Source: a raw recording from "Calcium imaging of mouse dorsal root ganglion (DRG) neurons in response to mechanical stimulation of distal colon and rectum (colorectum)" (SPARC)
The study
The authors keep mouse DRGs connected to the colorectum ex vivo, in 32–34 °C Krebs solution, and image whole ganglia from T12 to S1 to learn which sensory neurons respond to colorectal stimuli and where they lie. Stimuli include distension, flow along the lining (mucosal shear) and chemicals.

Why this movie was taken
It is one of many recordings made to survey responses across ganglia and animals, not chosen for what it shows. It shows a T13 ganglion of mouse 20200826 (zymosan group; sex and age not given). VGLUT2 sensory neurons express GCaMP6f, brighter when calcium rises; few neurons in a ganglion serve the colon. The stimulus, inferred from the file name, is probably graded distension (15 to 60 mmHg); onset times are not recorded. Left: widefield fluorescence, reduced in size. Right: the same field aligned, showing local rise over baseline relative to surroundings (black none, white 6%), lightly smoothed; it hides field-wide changes, and movement, focus shifts or debris can light it up. Rings or crescents there are probably dust. One frame in 7 of 1225 is kept (175), so brief events can be missed. Scale and frame timing are unknown; complete recordings of this series last about 30–35 s.

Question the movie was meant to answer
Do any neurons in this ganglion change their calcium signal during the recording, and if so, which, when and for how long?

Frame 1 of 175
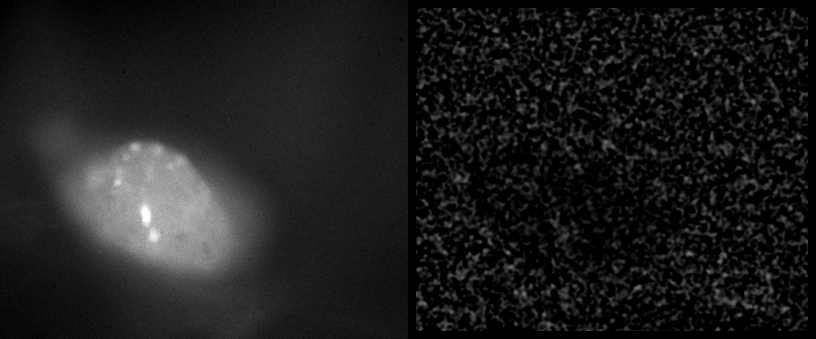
This T13 dorsal root ganglion is a capsule packed with the cell bodies of sensory neurons. Each neuron has one axon that splits, one branch running to the periphery and one toward the spinal cord. At this level a small minority probably reach the colorectum, through the splanchnic nerves. In such afferents, stretch of the gut wall opens mechanosensitive channels at the endings. Spikes then travel to the ganglion and invade the soma, where voltage-gated channels admit calcium and GCaMP6f brightens. The probable stimulus, graded distension, asks which somata receive that traffic and at what load; zymosan can sensitise these afferents in other work, though one ganglion cannot show that here.

For now the ganglion looks quiet. Its oval body glows diffusely, as expected from many VGLUT2 neurons at resting calcium blurred together by widefield imaging. Two very bright spots near the middle and several smaller ones along one margin stand out, but the rise map holds only fine noise at their positions, so their brightness is standing rather than a response. They could be neurons with high expression, damaged cells loaded with calcium, or autofluorescent material. The noise is weaker over the ganglion, probably because brighter tissue gives steadier fractional readings.

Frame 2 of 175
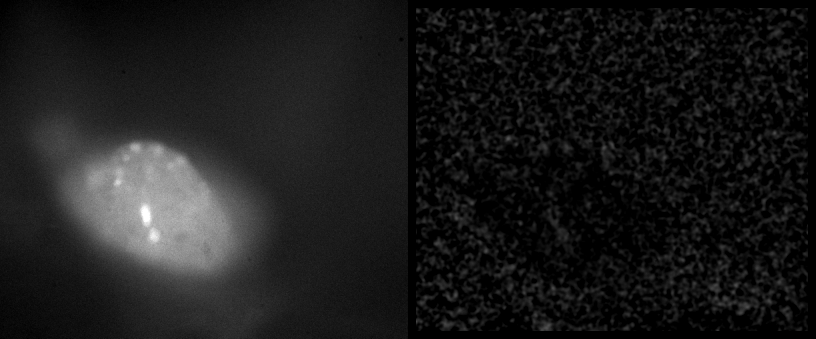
The ganglion stays quiet over this short interval, with no soma showing a calcium rise that stands clear of the noise. The rise map has a faint streak where the two brightest spots lie, and equally weak smudges along the ganglion's edges. All of these are about as strong as the surrounding flicker. A slight shift of the tissue would produce this pattern, because it changes the signal most where brightness is steep. A small calcium rise in the bright cells can't be excluded, but it would need to grow or persist in the same soma to count.

If the colorectum is not yet being stretched, this is the expected resting state: silent colonic afferents send no spikes to open calcium channels in their somata. Since the stimulus onset is unknown, the quiet could equally mean a load below threshold, or few colonic neurons in view.

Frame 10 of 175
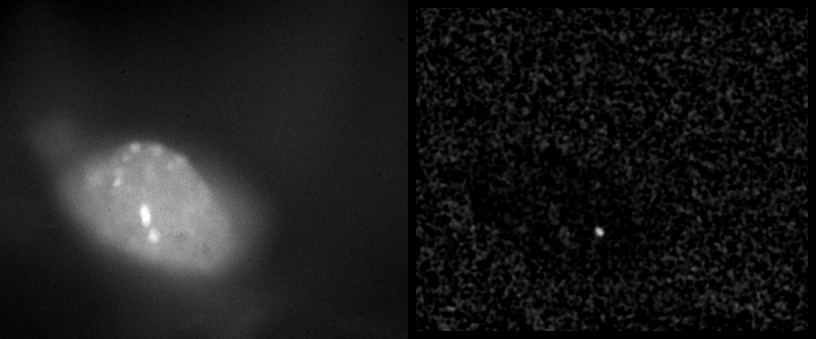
One neuron inside the ganglion has raised its calcium, the first convincing response so far. Its soma was at baseline through frame 7, began to rise at frame 8 and by frame 10 is about 7% brighter in the plain fluorescence, most of the way up the 6% rise scale after smoothing. If the recording has the usual length, that climb takes about half a second, fitting spikes invading the soma and opening voltage-gated calcium channels. Growth between samples suggests several spikes adding up, though the spike count can't be read.

The ganglion also shifts slightly at frame 8, by a small fraction of a soma's width. The signal is compact, one cell in size, and lies where brightness is even, so such a shift can't create it. The coincidence still matters: a second recording of this ganglion shifts at the same moment, so the gut was probably being loaded and tugging the nerve. This neuron could then be an afferent recruited within a fraction of a second of that load. One matched onset may also be chance, so spontaneous firing remains possible.

The two standing bright spots show no sustained rise, weakening the case that their earlier streak was activity.

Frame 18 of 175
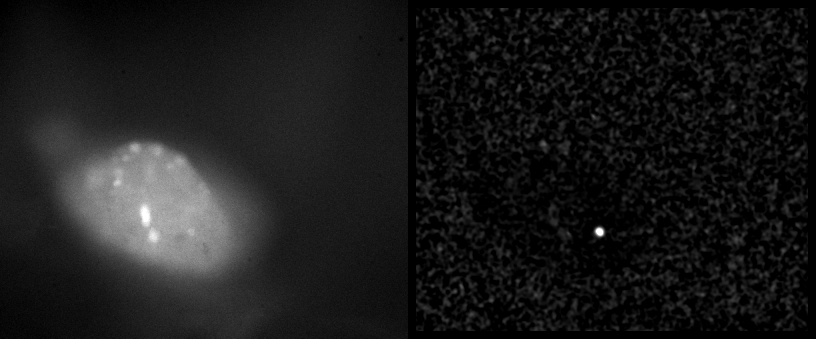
The same neuron keeps loading calcium, so it is probably still firing rather than having fired one brief burst. Its soma passes the top of the 6% scale by frame 11 and stays there through frame 18. In the plain fluorescence, where it is not clipped, it keeps climbing until about frame 16, to roughly 14% above rest, and shows as a small bright cell where only diffuse glow was seen before. Out-of-focus light from neighbours probably makes the true rise larger.

If the recording has the usual length, the climb and hold now cover nearly 2 s. In other mouse DRG recordings, one spike raises GCaMP6f fluorescence by a few percent, the signal returns to baseline within 1–2 s, and spikes above about 0.5 Hz add together (PMC6513768). A climb that continues for over a second therefore suggests repeated spikes keeping calcium entry ahead of pumping and buffering.

The tissue stays displaced through this hold, so sustained discharge would suit an afferent under a held load, but ongoing spontaneous firing remains possible. No other soma joins clearly: faint patches near the upper margin and bright spots stay near noise level.

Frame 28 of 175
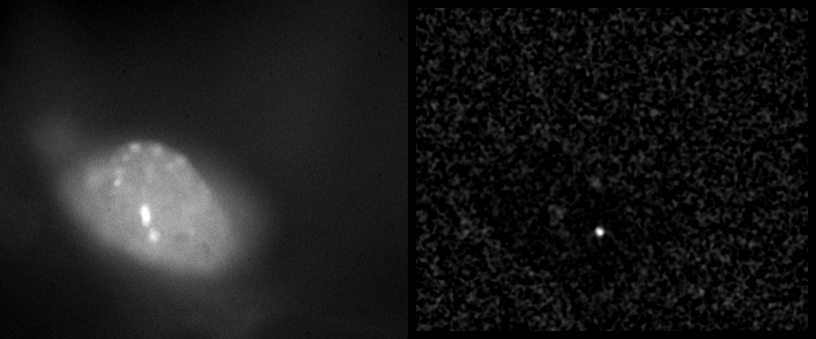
The active neuron is now clearing calcium, which suggests its firing has slowed or stopped. In the plain fluorescence its soma holds a steady plateau, about 13–14% above rest, through frame 26, then drops to under two-thirds of that by frame 28. The rise map is still clipped at its centre but shrinks over the same frames. Because the plateau can be followed without clipping, the hold looks real: if the recording has the usual length it lasted over 2 s, longer than a short burst followed by slow clearance should allow when DRG somata recover within 1–2 s (PMC6513768). Continued firing until about frame 26 is the better reading.

The tissue has not moved back to where it was before the rise, so if a load is still being held, the neuron is probably adapting to it; afferents of the splanchnic pathway adapt faster to held distension than pelvic ones (PMC6288476). The end of a spontaneous burst would look the same.

A weaker site toward the upper margin flickers up at frames 22–25 and again at frame 28. Both are small, but their shared position makes a second, weakly firing or deeper soma possible.

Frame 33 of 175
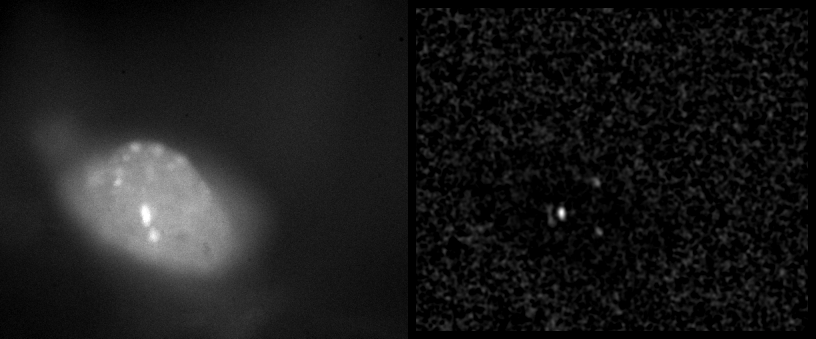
The ganglion's activity is passing to other cells: the first neuron is finishing its clearance, down to about a fifth of its plateau by frame 33, while two other sites rise. The stronger begins at frames 28–29 and reaches the top of the scale by frame 33, about 1 s if the recording has the usual length. That is at least as fast as the first neuron's climb, as expected if a soma there is invaded by a train of spikes. It abuts the brightest standing spot, with a faint crescent on the spot's opposite flank, so movement needs ruling out. The tissue had already shifted at frame 8 while this site stayed at baseline for twenty frames, and it is rising well before the tissue shifts back at frame 33. A neuron beside the spot is therefore the better explanation.

The weaker site, toward the upper margin, peaks at frames 31–32 at about 4% above rest, then eases. It is compact and in the same place as its earlier flickers, so a small response, or a deeper blurred soma, is likely.

The second neuron starts late in the first displacement, not at its onset, so if that displacement marks a gut load, this cell was not recruited by the load's arrival.

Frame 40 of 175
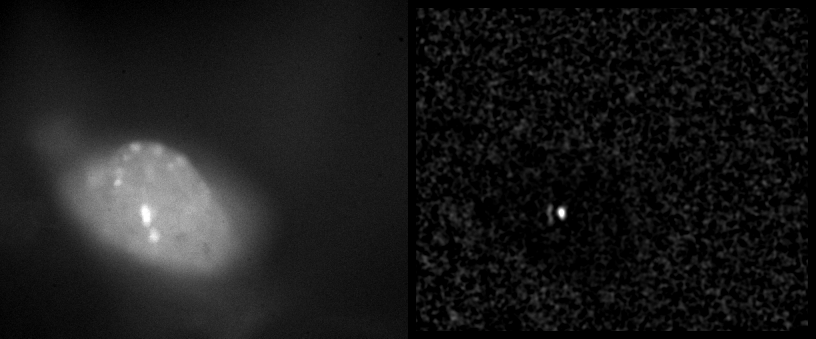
Activity has narrowed to one cell, as the other two return to baseline. The first neuron merges with the noise by about frame 36, ending a visible response of roughly 5 s if the recording has the usual length; its final fall took 1.5–2 s, which fits calcium clearance after spiking stops. The upper site fades over the same frames, so its rise was brief as well as small, as expected if a short burst was followed by calcium extrusion.

The neuron beside the brightest standing spot does the opposite. In the plain fluorescence it levels off about 10% above its value in the quiet ganglion and holds there through frame 40, so it is probably still firing. Its bright area is about the size of the first neuron's soma and has no dark partner, which a sliding edge should leave. The tissue moved back at frame 33 without interrupting its rise, which also argues against movement as the cause.

The faint crescent on the spot's opposite flank persists. It lies on a steep brightness edge that small shifts do affect, and may include scattered glow from the active cell; the spot's own core stays near noise, so the spot itself probably isn't responding.

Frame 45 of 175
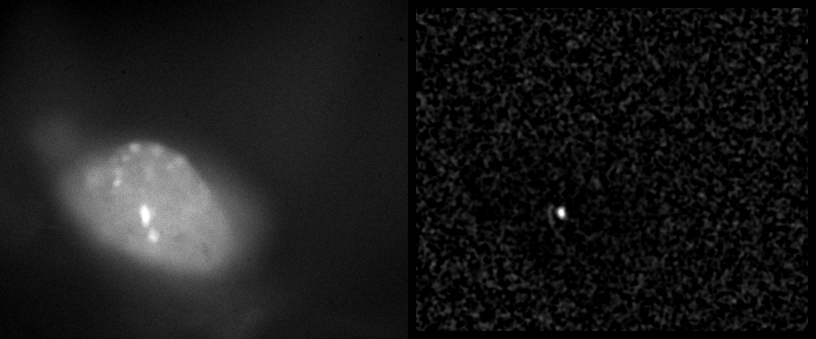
Two cells are active: the neuron beside the brightest standing spot holds its calcium up, and the weak cell toward the upper margin fires again. The stronger one stays level in the plain fluorescence from frame 40 to 45, so spikes are probably still balancing calcium extrusion. If the recording has the usual length, it has been raised for about 3 s. The weak site rises at frames 43–45 to about 2.5%, several times its usual scatter and in the same place as its larger rise around frame 31. That looks like another brief burst, or even one or two spikes, in the same soma.

The ganglion shifts again at frame 41, in the direction it moved at frame 8. Recordings labelled distension from this ganglion and from two other ganglia also move at frames 40–41, whereas a mucosal-flow recording does not. A second pressure step is therefore the likeliest cause. The strong cell's plateau doesn't jump with this shift, so it is neither a movement signal nor visibly driven harder by the new load.

The first neuron stays silent, although a stretch afferent recruited by a weaker load would be expected to fire again under a stronger one.

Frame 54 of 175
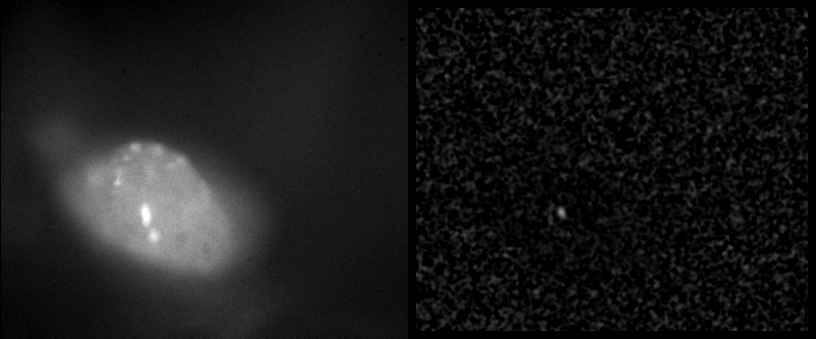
The neuron beside the brightest standing spot is now losing calcium, as expected if it has slowed or stopped firing and is clearing through its pumps and stores. It holds its plateau through about frame 50, then falls by half by frames 53–54, still clear of the noise. If the recording has the usual length, it has been raised for nearly 5 s, and this decline has taken under 1 s so far. The tissue stays displaced throughout, and the fall begins well after the shift at frame 41, so neither movement nor the end of a load explains it. Adaptation, or the end of a spontaneous burst, fits better.

The crescent on the spot's other flank fades over the same frames. Scattered light from the active cell would do that, although this rim also responds to small shifts.

The weak upper cell's second rise is over by about frame 47, and the first neuron does not return. If the tissue shift at frame 41 marks a stronger distension, neither of the two stronger cells follows its onset or sustains firing through it, unlike the wide-range muscular afferents described in other work (PMC6288476).

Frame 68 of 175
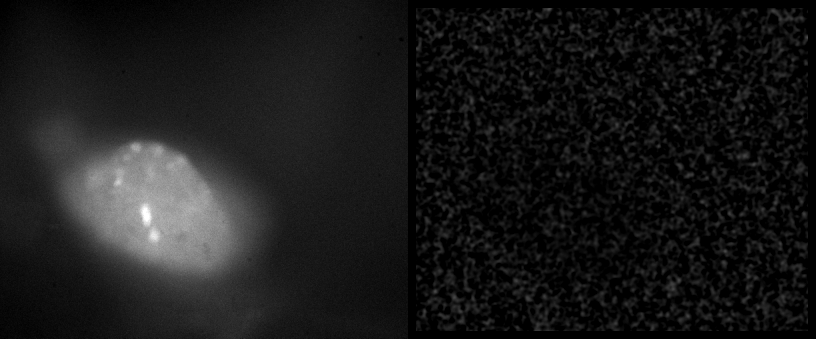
The neuron beside the brightest standing spot fires once more before falling silent. After dropping to about a quarter of its plateau by frames 55–56, its calcium rises again at frames 57–58 to about half the plateau, then clears into the noise by about frame 66. If the recording has the usual length, that second rise is abrupt, within one sampling step, and its fall takes 1.5–2 s, close to the first neuron's clearance. A short extra burst of spikes explains this well. In all, the cell was raised for roughly 7 s.

This second rise has the same position and size as the main one, and the tissue doesn't shift back until frames 65–66, when the signal is almost gone. A tissue movement relaxing gradually would not rebound in this way, so a calcium response is now well supported.

By frame 68 no soma stands above the noise. If the shift back marks unloading of the gut, this cell's last activity had ended before it. The irregular timing of its two bouts within the displaced period suits ongoing spontaneous discharge better than a response locked to the load.

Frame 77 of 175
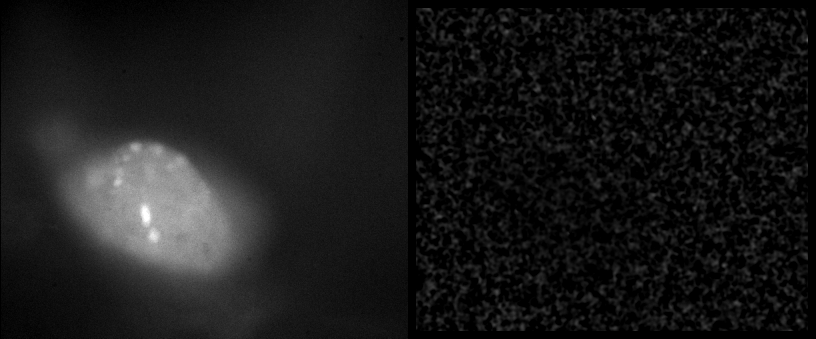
The ganglion's neurons stay at rest while the tissue is pulled again: no soma raises its calcium clearly from frame 68 to 77, although the ganglion shifts at frame 74. This is its third such shift, 33 frames after the second and in the same direction. Recordings labelled distension from this and other ganglia shift at frames 73–74 too, so it probably marks another pressure step.

If the recording has the usual length, the ganglion has been quiet for about 2 s and the first neuron for 7–8 s. Both strongly active cells have had time to clear their calcium, so a new burst should stand out. The weak upper site brightens at frames 76–77, but no more than the strongest noise elsewhere.

The missing response matters. If pressure rises from step to step, muscular stretch afferents that fired to a weak load should fire to this stronger one too. Silence suggests that the first neuron adapted or became less responsive, or that its earlier match with the first shift was chance. Sparse firing could still go undetected.

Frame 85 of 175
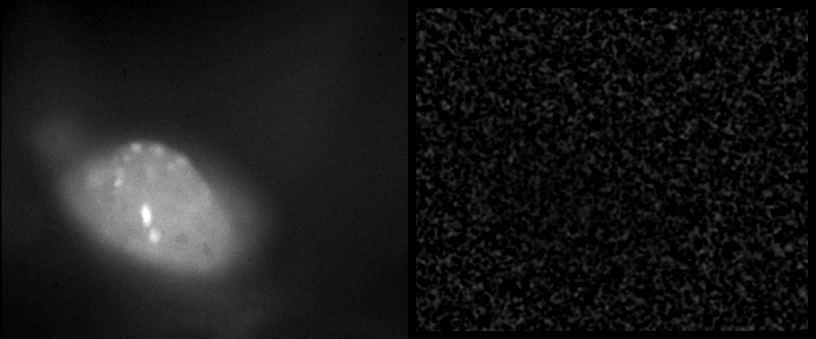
The ganglion remains at rest: no soma raises its calcium above the noise from frame 77 to 85, and the sites of all three earlier rises stay dark. The tissue meanwhile stays in the displaced state it entered at frame 74, jittering slightly. If the gut is being held at a higher pressure, no neuron in this focal plane is firing enough to show.

If the recording has the usual length, this quiet has lasted between 3 and 4 s, shorter than either strong response. That makes rapid, regular spontaneous bursting less likely in these cells, but occasional bursts are still possible. Adapted afferents would be silent too. Silence alone can't choose between these, because sparse spikes may admit too little calcium to show through the out-of-focus glow of neighbouring somata.

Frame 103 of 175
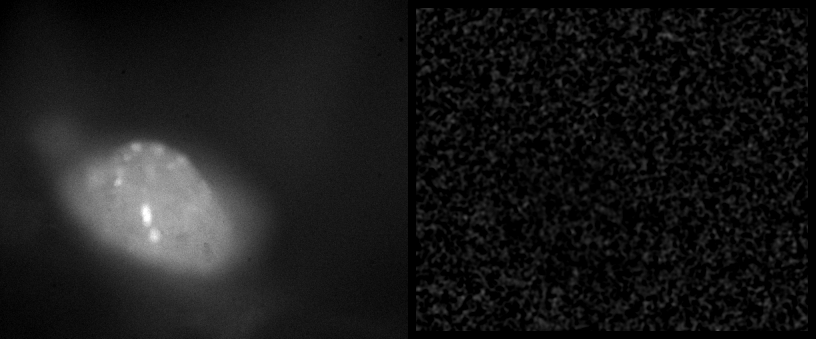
The ganglion's neurons stay at rest through the end of this displacement: no soma raises its calcium clearly from frame 85 to 103, including at the three earlier sites. If the recording has the usual length, the quiet has lasted about 6–7 s. The tissue shifts back at about frame 99. A faint patch below the ganglion, outside its cell bodies, is present while the tissue is displaced, strongest around frame 95, and gone by about frame 101. It therefore belongs to tissue moving with the pull. A faint patch at the ganglion's flank around frames 92–98 lies on a sloping edge and is no stronger than noise peaks.

Three displacements have now come and gone, each about 25 frames long. In earlier work of this type, pressure was stepped through 15, 30, 45 and 60 mmHg for 5 s each (PMC6513768), which fits that length if the recording has the usual duration. On that reading the third and stronger step recruited no visible neuron. Either few colonic afferents lie in this focal plane, or those active earlier have become less responsive, or were never driven by the colon.

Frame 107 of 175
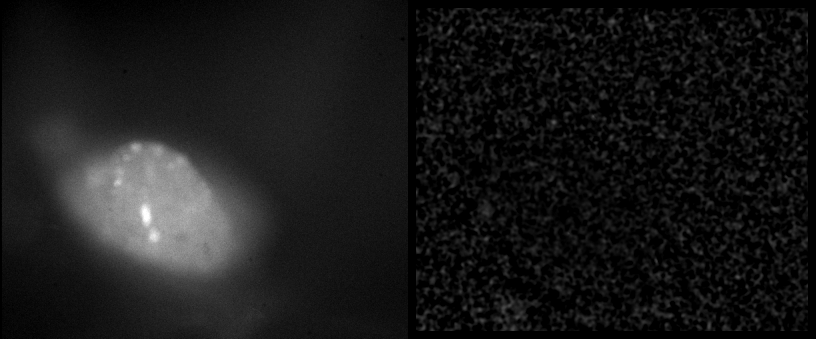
The ganglion's neurons show no convincing calcium rise over this short interval, less than 1 s if the recording has the usual length, so their firing probably stays too sparse to load the somata visibly. A faint patch appears at one flank of the ganglion only at frame 107. It is weak, just above the flicker, and lies where the ganglion's brightness falls away, so it doesn't yet count as a new responder.

The tissue shifts again at frames 106–107, 33 frames after the third shift, just as the third followed the second. Recordings labelled distension from this ganglion and another mouse also shift at frame 106, so this is probably a fourth pressure step pulling on the gut and its nerve rather than stray bath flow. The movement accounts for the stronger patch below the ganglion, outside its cell bodies, and could produce the flank patch. A calcium response to the load should grow within one soma over the next frames, whereas motion should affect margins and bright spots together.

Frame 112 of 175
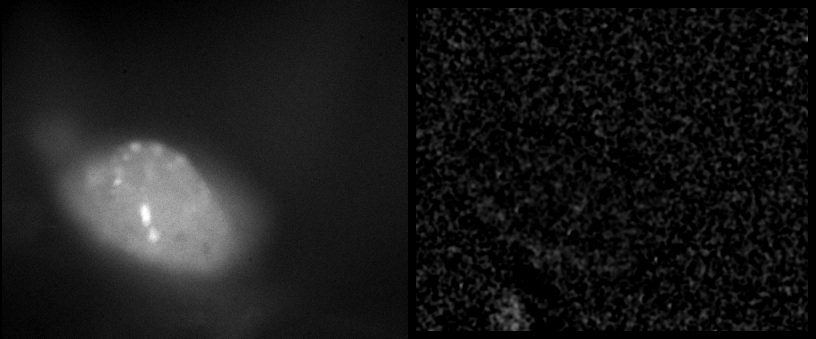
The ganglion is being displaced rather than visibly firing: no soma develops the compact, growing calcium rise that marked the first neuron. This fourth shift disturbs the surroundings more than the earlier ones. Tissue just outside the lower margin darkens by several percent, while the patch beyond the cell bodies brightens. The lower margin lights up as a weak band on the rise map from about frame 108, yet its plain fluorescence hardly changes, so the band is mostly contrast with the darkened strip and not neurons loading calcium. Tiny fixed specks that light up together from about frame 110 fit dust sliding relative to the aligned tissue.

The flank patch from frame 107 persists but stays faint and doesn't grow over roughly 1 s, if the recording has the usual length, so it still isn't a responder. If this is the highest pressure step, high-threshold afferents would be the cells most expected to join now. Any that do are out of this focal plane or firing too little to see.

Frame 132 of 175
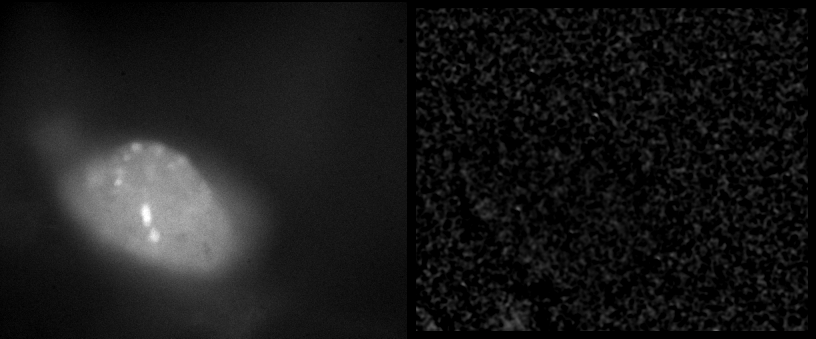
The ganglion stays displaced until about frame 131 and then eases back, with no neuron showing a convincing calcium rise. The weak band along its lower margin, the dark strip outside it and the patch beyond the cell bodies all persist through about frame 130, then weaken together by frame 132. If the recording has the usual length, that takes about half a second, faster than the first neuron cleared its calcium. Such a joint, quick change across cells and cell-free surroundings is the tissue returning, not many somata stopping at once. The displacement lasted about 25 frames, like the earlier ones, and tissue in recordings labelled distension from this ganglion and another mouse returns at frames 130–131, so a pressure step has probably just ended.

The flank patch has waxed and waned with this movement rather than growing. A faint remnant at frame 132 could be a weak or deep soma, but only if it strengthens while the margin stays calm. The three earlier sites remain silent, now for at least 11 s, so the strongest pull of the series hasn't visibly recruited those cells.

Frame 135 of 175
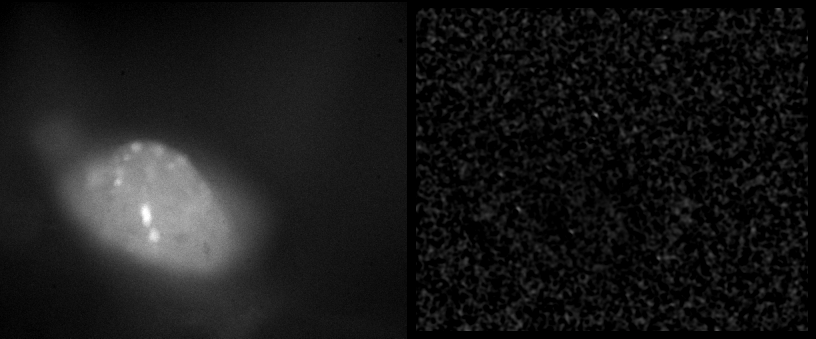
The ganglion has settled, and no neuron's calcium rises above the noise as it does so. The band along its lower margin and the patch beyond the cell bodies keep fading, both lost in the flicker by frame 135, about half a second later if the recording has the usual length. The faint flank remnant, which I said would count as a soma only if it strengthened once the margin was calm, instead weakens almost to noise. That makes tissue movement its likeliest cause, although a very small calcium signal can't be excluded.

The fixed dust specks stay lit, so the ganglion has probably not returned fully to its original position. A new weak smudge at frames 134 to 135 lies in the blurred halo beyond the opposite flank, so it isn't evidence of a neuron firing. The three earlier sites stay dark, so neither the displacement nor its easing has visibly recruited those cells.

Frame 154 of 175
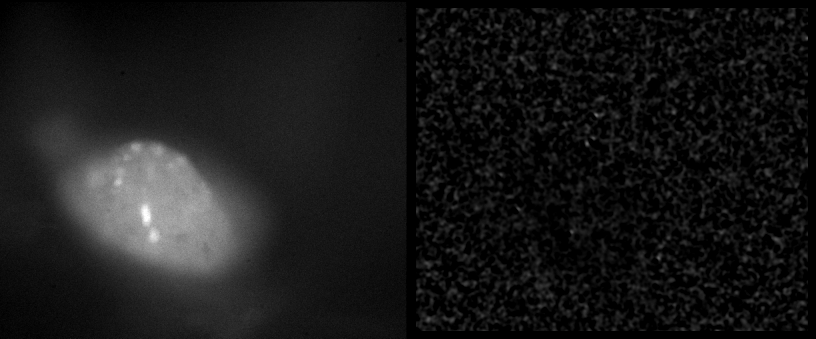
The ganglion stays at rest, with no soma raising its calcium convincingly from frame 135 to 154, about 3.5 s if the recording has the usual length. The flank site flickers faintly around frames 138 and 145 but is lost in the noise by frame 154. It therefore lacks the sustained climb and slow clearance of the first neuron, and its position on a sloping edge explains it at least as well as sparse firing. The weak upper cell's site brightens at frames 151–152, but only to the level of noise peaks, so it can't be counted as another burst. The smudge beyond the opposite flank disappears, while the dust specks stay lit.

No fifth displacement follows at the interval of the earlier four, so the series of loads has probably ended. The first neuron has been silent for over 19 s and the cell beside the brightest spot for at least 15 s. Release of the load brings no rebound firing in either. The first cell remains the one whose onset coincided with a tissue shift, and it did not repeat with the later three.

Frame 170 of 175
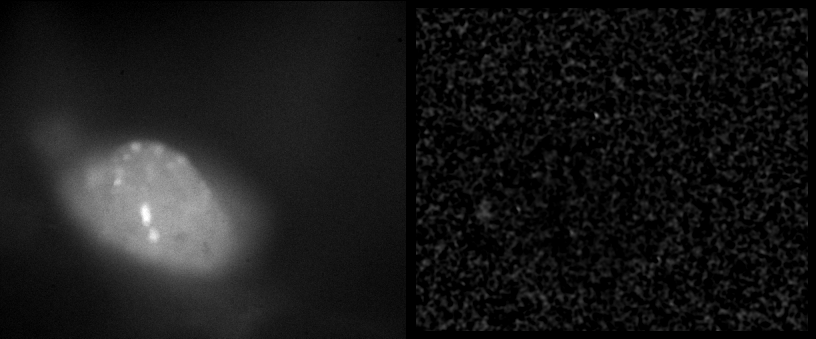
The ganglion remains at rest, and the returning patch at its flank is not yet evidence of a firing cell. The patch emerges around frames 160 to 165, weakens at 167 and is somewhat clearer at frame 170. It stays far below the top of the scale and is blurred over about twice a soma's length, unlike the compact first neuron. In the plain fluorescence this part of the ganglion has gained slowly on the rest since about frame 90, by some 2% in all. Such a drift fits uneven bleaching or a slow change in the tissue's tilt, on which small fluctuations ride; bursts of spikes should instead rise fast and decay within seconds. A faint patch at about the same place appears in the other recording of this ganglion, so the edge itself may be prone to it. A deep soma with slowly rising calcium can't be dismissed.

The two strongly active cells stay dark, now for about 20 s or more if the recording has the usual length, so nothing shows their recruitment by a renewed load.

